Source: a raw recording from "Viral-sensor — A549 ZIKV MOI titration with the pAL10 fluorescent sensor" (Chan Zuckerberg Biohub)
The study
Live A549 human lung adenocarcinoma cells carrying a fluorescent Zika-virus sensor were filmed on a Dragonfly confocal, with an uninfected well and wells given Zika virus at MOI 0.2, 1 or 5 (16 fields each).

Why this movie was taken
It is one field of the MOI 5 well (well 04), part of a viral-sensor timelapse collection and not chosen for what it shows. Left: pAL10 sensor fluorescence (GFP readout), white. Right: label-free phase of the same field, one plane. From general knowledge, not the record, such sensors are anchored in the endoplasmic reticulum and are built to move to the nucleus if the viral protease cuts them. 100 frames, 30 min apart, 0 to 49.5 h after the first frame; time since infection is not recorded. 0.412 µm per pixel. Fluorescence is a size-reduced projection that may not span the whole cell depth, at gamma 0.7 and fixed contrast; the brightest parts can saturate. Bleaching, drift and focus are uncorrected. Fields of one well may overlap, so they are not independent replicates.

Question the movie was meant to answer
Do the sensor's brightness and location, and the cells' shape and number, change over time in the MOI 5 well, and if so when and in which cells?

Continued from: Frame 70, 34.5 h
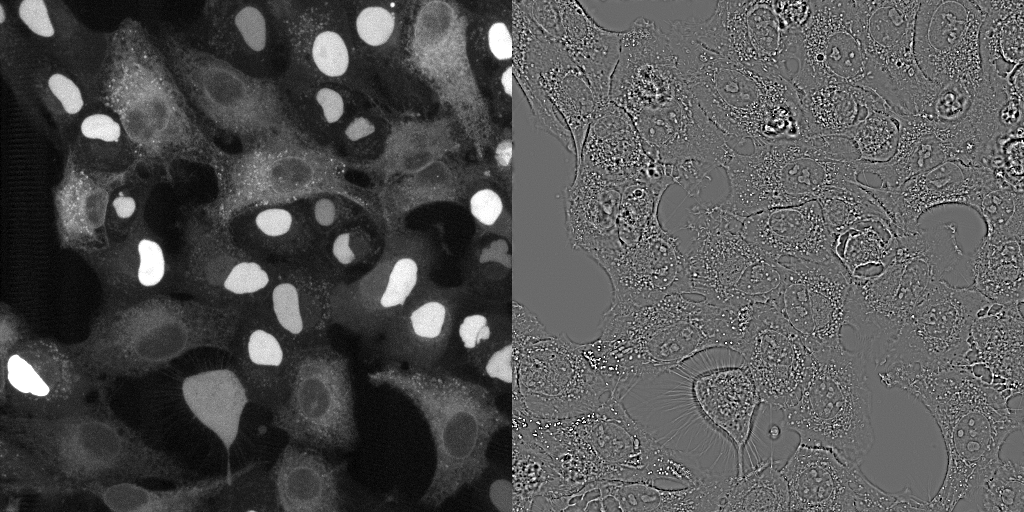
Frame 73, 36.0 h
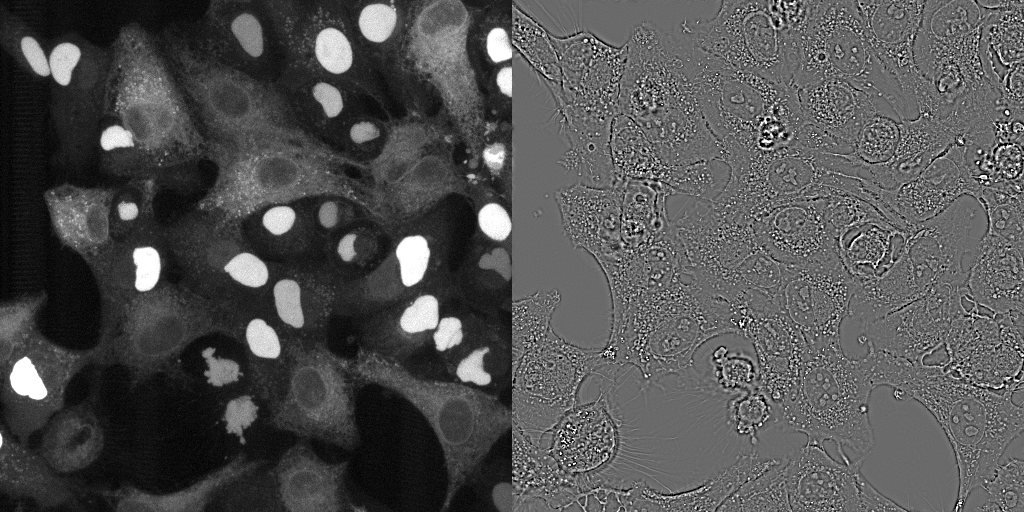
The converted cell in the lower sheet goes on to divide, so the nuclear loss at 34.5 h was again mitotic envelope breakdown. It stays a smooth, GFP-filled sphere at 35-35.5 h, then splits into two adjoining bodies by 36 h. Both are ragged and blebbing. Blebs are common as cells divide, when cortical tension is high, and both bodies keep their GFP, but neither has a visible nucleus yet; respreading and refilled nuclei would rule out death at mitotic exit.

An uncut cell at lower left, flat at 35.5 h, has rounded up by 36 h around a dark, irregular patch, probably chromosomes excluding ER membrane.

At the right edge, bright fragments gather around the cell that pulled back at 33 h, strengthening the case for apoptosis. Nearby converted nuclei remain lobed or deeply indented without losing GFP. Meanwhile an uncut cell extends a protrusion across the lower-right opening toward its neighbour, so closure continues. No new conversion is clear.

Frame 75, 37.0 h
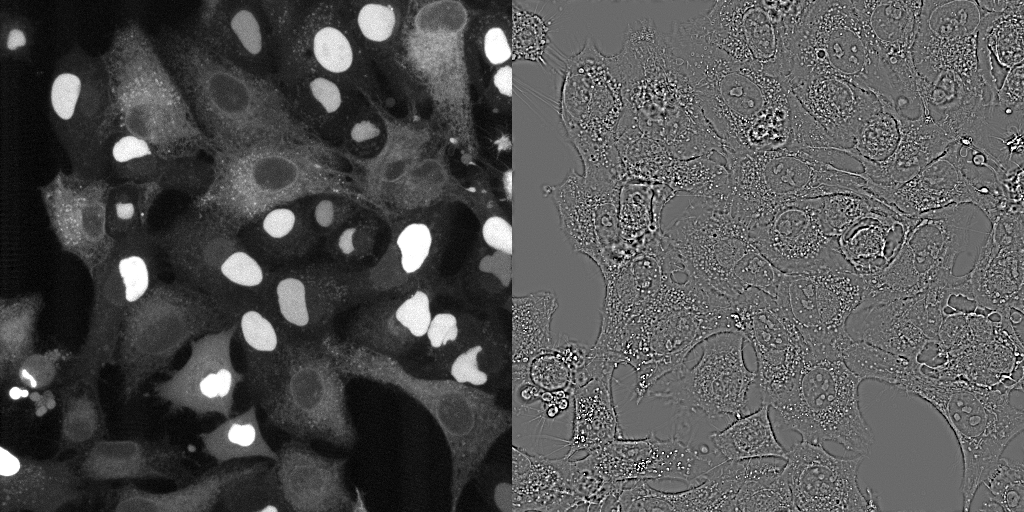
The two blebbing bodies in the lower sheet were daughters in late division, not dying cells. By 36.5 h both have respread with nuclei already brighter than their cytoplasm, and by 37 h these are intense, as rebuilt nuclei gather freed GFP again. The upper daughter's nucleus is bilobed, perhaps from incomplete rounding-up of the new envelope. The uncut cell at lower left also divides: two compact daughters lie there by 36.5 h, and their nuclei stay no brighter than the cytoplasm at 37 h.

Beside them, a converted cell dies. Spread with a smooth nucleus at 36 h, it has contracted by 36.5 h around a broken, bright signal and vacuole-like holes, and by 37 h it is a round body with blebs and detached fragments. This looks apoptotic, but its fragments keep bright GFP, unlike earlier deaths, so probably the membranes have not yet leaked.

At the upper left, a converted cell retracts into a compact body with a small bright nucleus and retraction fibres; early death is possible.

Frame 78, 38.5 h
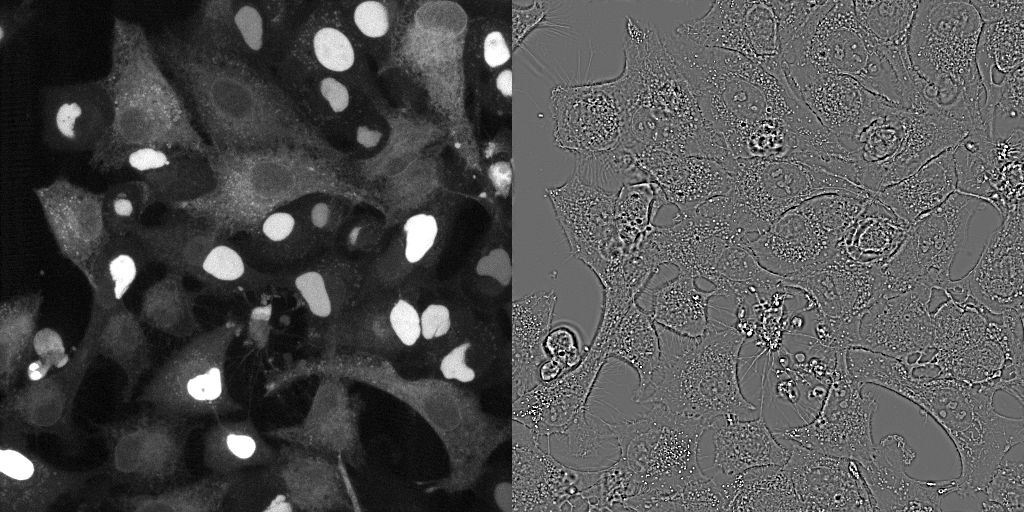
A converted cell in the central sheet dies while its neighbour divides. The dying cell is spread with a smooth, oval nucleus at 37.5 h, but by 38 h is a blebbing cluster with little nuclear GFP; by 38.5 h a fragmented remnant hangs on retraction fibres. This is probably apoptosis with leakage of freed GFP, and the smooth nucleus shows that gross nuclear deformation need not precede death. The neighbour's nucleus has lost most of its dark contrast by 37-37.5 h, so it may be starting to cut the sensor, although ER overlying a thickening cell could look the same. It rounds up at 38 h around a dark patch, probably chromosomes excluding ER, and leaves two compact daughters by 38.5 h without bright nuclei.

At the upper-left free edge, a converted cell's oval nucleus notches at 38 h and becomes a pitted crescent by 38.5 h. Growing vacuoles or replication membranes probably indent it, although early nuclear collapse is possible; so severe distortion can develop within about an hour.

The lower-left corpse rounds into smooth, swollen bodies that still hold GFP, perhaps moving toward lysis. The two converted daughters in the lower sheet keep intense nuclei.

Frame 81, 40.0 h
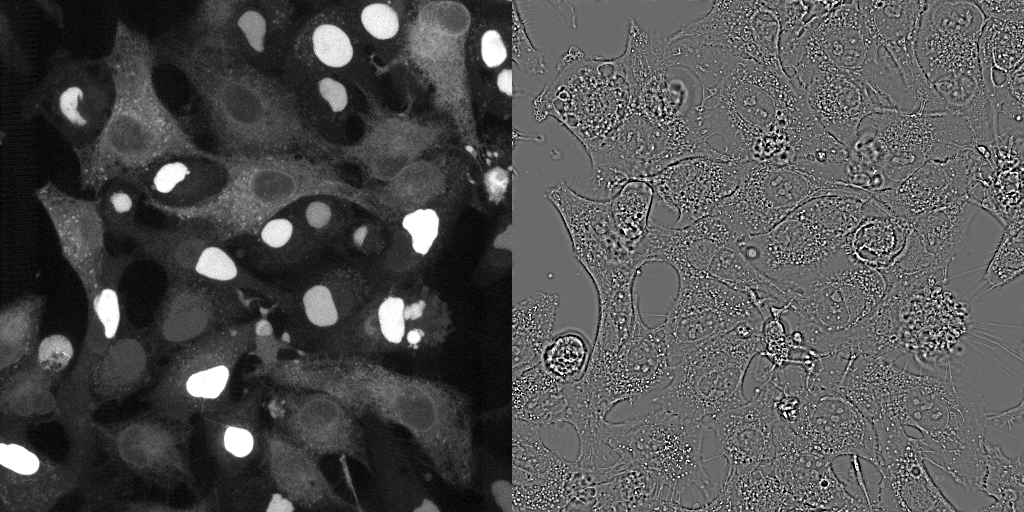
Two new cells begin converting while others die. The pair of daughters born by 38.5 h in the lower-left sheet have nuclei slightly above cytoplasmic level at 39 h and clearly brighter by 39.5-40 h. Their parent's nucleus was already losing its dark contrast before mitosis, so cleavage may have begun then, or soon after division.

Near the right edge, two notched or lobed nuclei dim together by 39.5 h as GFP floods the surrounding cytoplasm. This suggests a shared cytoplasm, though adjacent cells could leak in parallel. By 40 h a round, heavily blebbing mass with bright fragments has pulled back onto retraction fibres. Apoptosis is likelier than mitosis; a nucleus beside it remains bright. In the upper sheet, a dim converted nucleus disappears by 39 h over a compact, refractile body, probably another death.

The crescent-nucleus cell at the upper-left edge contracts but keeps its GFP, which weakens the idea of immediate nuclear collapse. Uncut cells spread to close most of the lower-right opening, while the lower-left corpse rounds into one GFP-holding sphere rather than lysing.

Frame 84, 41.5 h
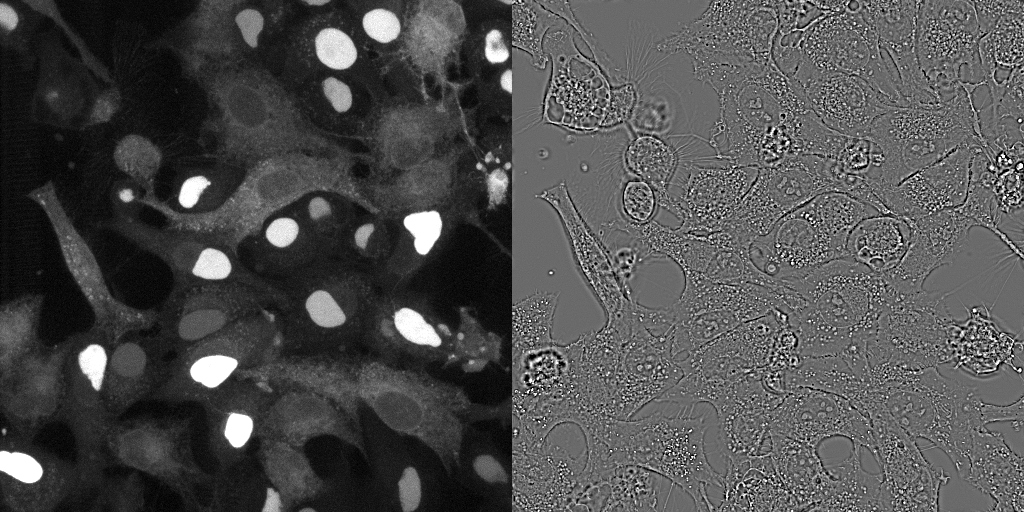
Late lysis now follows an earlier death, while cells that have not cut the sensor divide or contract. The GFP-holding lower-left corpse fades sharply by 40.5 h and is nearly dark by 41.5 h, so its membrane probably leaked after all, about 4 h after collapse.

The crescent-nucleus cell at the upper-left free edge retracts, and phase shows a compact granular core bordered by large vacuole-like compartments. Its bright nucleus shrinks through 41 h and is missing at 41.5 h, but its cytoplasm does not brighten. The GFP has therefore not simply spread through the cell: either it has escaped, or the nucleus has been lifted out of the imaged depth as the cell thickens.

Beside it, an uncut grainy cell retracts between 40.5 and 41 h, with dark, irregular patches that could be chromosomes. By 41.5 h a thin bridge joins a smooth ball on retraction fibres to a smaller grainy body, so this is probably cytokinesis. Another uncut cell at the upper right contracts and leaves branching threads.

The recently converting daughters in the lower-left sheet keep nuclei brighter than their cytoplasm, supporting sustained cleavage.

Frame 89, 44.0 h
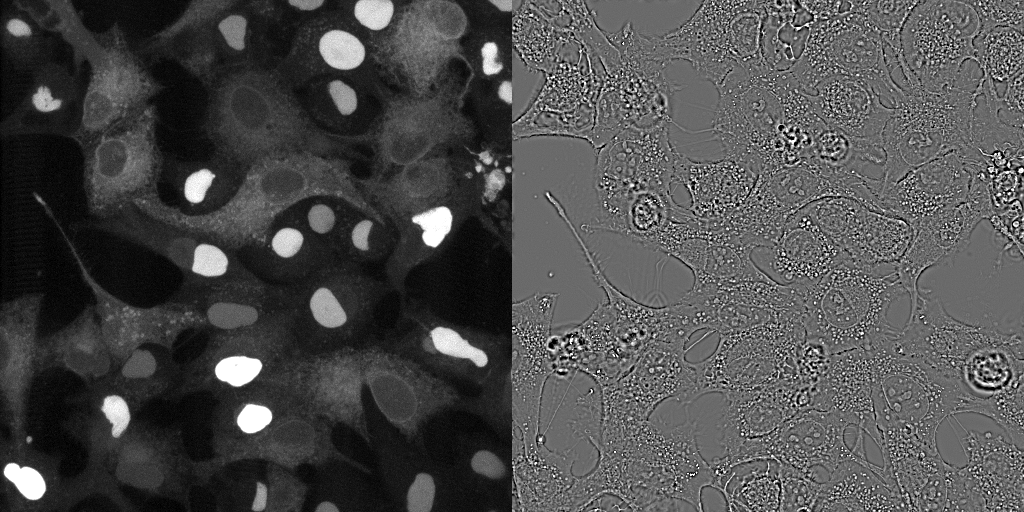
Two upper-left neighbours survive this interval, one by dividing and one after losing its nucleus from view. The crescent-nucleus cell is respreading by 42 h, and its bright, notched and pitted nucleus is back, at roughly its 40 h signal by 43 h, persisting to 44 h. Because its cytoplasm never brightened meanwhile, release and re-import of GFP is a poor explanation; the nucleus was probably lifted out of the imaged depth while the cell was retracted.

The uncut ball and the body bridged to it spread by 42 h as two daughters, with dark, rimmed nuclei by 42.5 h. These stay dark through 44 h, so this pair shows no detectable cleavage. The contracted uncut cell at the upper right also respreads around a rimmed nucleus, without visible division.

True death looks different: the blebbing mass at the right edge condenses into a round corpse and loses its remaining GFP by about 43-43.5 h, while the bright nucleus beside it persists. Among the lower-left cells, a converted nucleus shrinks and crumples from 42.5 h but keeps its GFP, as the elongated punctate cell pulls into the sheet, trailing a thin tail.

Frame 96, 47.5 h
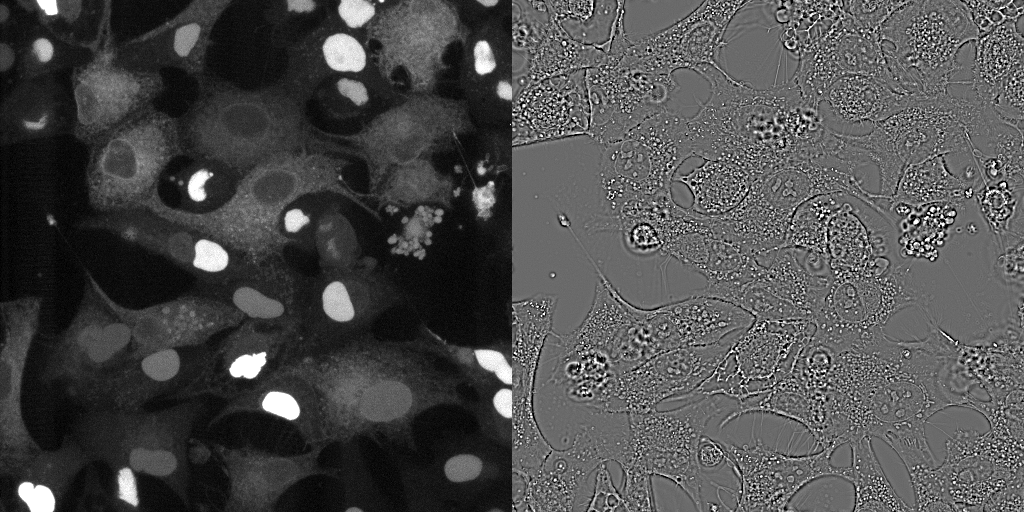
Late infection now shows fresh sensor cutting alongside rapid death. The large grainy cell in the lower sheet has a nucleus about half as bright as its ER at 44 h; contrast fades over 45-46.5 h, and by 47.5 h the nucleus is clearly brighter. Two smaller cells in the lower-left sheet follow, one by about 45.5 h and one by 47.5 h. All stay spread, so probable Zika protease activity can appear more than 30 h after the first conversions.

Beside the right-hand opening, a converted cell keeps an intense, notched nucleus at 46 h. By 46.5 h freed GFP floods its still-spread cytoplasm; by 47 h the cell is a cluster of round, GFP-holding blebs. Nuclear leakage thus precedes apoptotic-looking collapse, with plasma-membrane fragments probably still sealed.

In the central trio, the crescent nucleus thins and vanishes by 46 h, and the middle one shrinks and is gone by 47.5 h, leaving faint GFP in an oval body; probably nuclear failure, though mitosis is possible for the second. The upper-left crescent's GFP swings several-fold between frames without a lasting loss, probably as the nucleus moves through the imaged depth.

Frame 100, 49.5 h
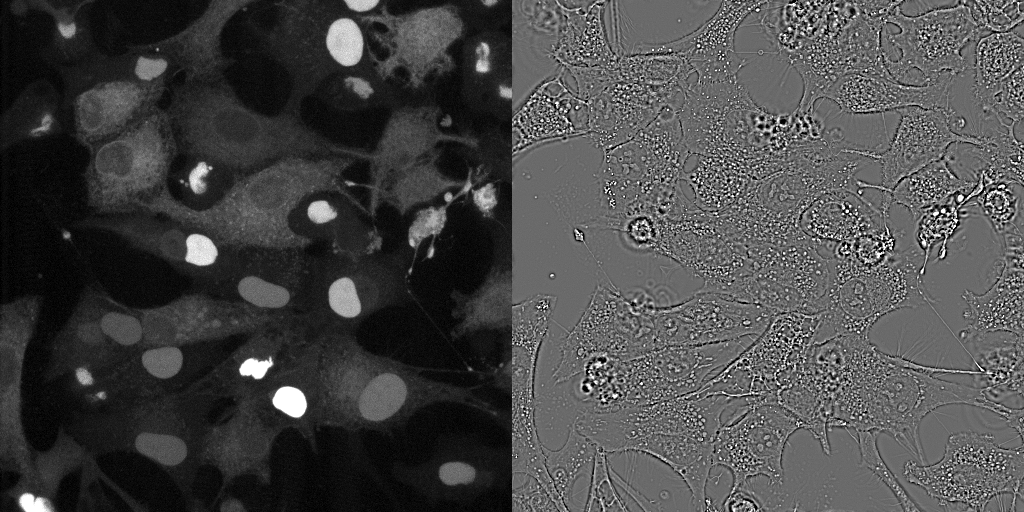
The infection ends its recorded course with one more death and late-converting cells that keep moving sensor into their nuclei. In the central trio, the oval cell left with faint GFP at 47.5 h becomes a granular, blebbing body by 48 h and loses most of its remaining GFP by 49 h, so its nuclear loss was failure before death, not mitosis. Its partner's small nucleus persists.

The blebbing cell beside the right-hand opening stretches into spikes at 48 h, then compacts into a fragment trailing beaded threads. These resemble apoptopodia known from other apoptotic cells, but could be retraction fibres; its GFP persists, so some membranes probably remain sealed.

The large grainy cell's nucleus increasingly outshines its cytoplasm while it stays spread, supporting continued cleavage. Neighbouring grainy cells at the upper left still have dark, rimmed nuclei at 49.5 h. Conversion is thus staggered and incomplete, and survival after it varies. In the uninfected fields examined, nuclei are still dark at 49.5 h and the cells keep spreading, which supports a viral cause for both conversion and these deaths without proving it for any one cell.

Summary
The A549 cells began with pAL10 mostly in an ER-like network around dark nuclei (0 h). They filled gaps by crawling and dividing. From about 11-13 h, a few nuclei filled with GFP and outshone their cytoplasm, as expected if Zika's protease cuts the sensor and the freed part is imported. By 22 h many cells had converted, but neighbours differed, probably through unequal infection or replication. Converted cells still migrated and divided: nuclear GFP flooded the cell at mitosis and refilled daughter nuclei (16-18.5 h, 32-34.5 h, 34-37 h). Uncut cells usually gave daughters with dark nuclei. From about 17 h some converted nuclei became notched or crescent-shaped, probably pressed by vacuoles or replication membranes. From 21.5 h converted cells died in a scattered fashion, blebbing and often losing nuclear GFP within 30 min. A few cells, one of them large and grainy, converted only at about 45-47.5 h, while others kept dark nuclei at 49.5 h.

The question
Largely yes for location and shape. Nuclei are dark at 0 h, the first convert at 11-13 h, many are bright at 22 h, and new conversions appear as late as 45-47.5 h, in some cells only. In a tracked cell the nucleus doubled from 13 to 17 h while its cytoplasm stayed level; total brightness remains uncertain through saturation and bleaching. Distorted nuclei follow from 17 h and blebbing deaths from 21.5 h. Fluorescent cover rises from 57% to about 88% at 27 h and falls to about 61% at 49.5 h. Phase still shows cells or remains over most of the field then, so dimmed cytoplasm explains part of that fall; cells were not counted. A second MOI 5 field also converts, by 14.5 h. In three uninfected fields, sampled frames show dark nuclei to 49.5 h, growing cover and no comparable run of deaths, which supports a viral cause; those fields start sparser. An MOI 0.2 field has a few bright nuclei already at 0 h, so nuclear GFP does not by itself date infection, whose start is unknown.

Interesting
1. Some grainy cells keep dark nuclei to 49.5 h beside converted neighbours, and others divide without converting. They may be uninfected, restrict replication (interferon restricts Zika strongly in A549 cells [PMC7290589]), or cut sensor too slowly to detect. The contrast is clear; its cause is not. Staining for viral RNA and NS3 after filming, and for interferon-response proteins, would separate these.

2. Nuclei can stay indented for hours. Vacuoles, seen in phase in some cells, or replication membranes, which gather on one side of the nucleus in Zika-infected A549 cells [PMC13288479], may press on them; this is plausible but unresolved here. The upper-left crescent vanished at 41.5 h and returned by 42 h with no cytoplasmic rise, so it probably left the imaged depth rather than rupturing. Three-dimensional imaging with ER, double-stranded RNA, lamin and rupture (cGAS or BAF) markers would test both.

3. Some dying cells lose GFP within 30 min, while others keep it in fragments for hours. This may reflect different timing of membrane leakage or different death routes. The difference is well supported, its mechanism uncertain. Caspase reporters, a membrane-impermeant dye and caspase or necroptosis inhibitors, with uninfected controls, would test it.

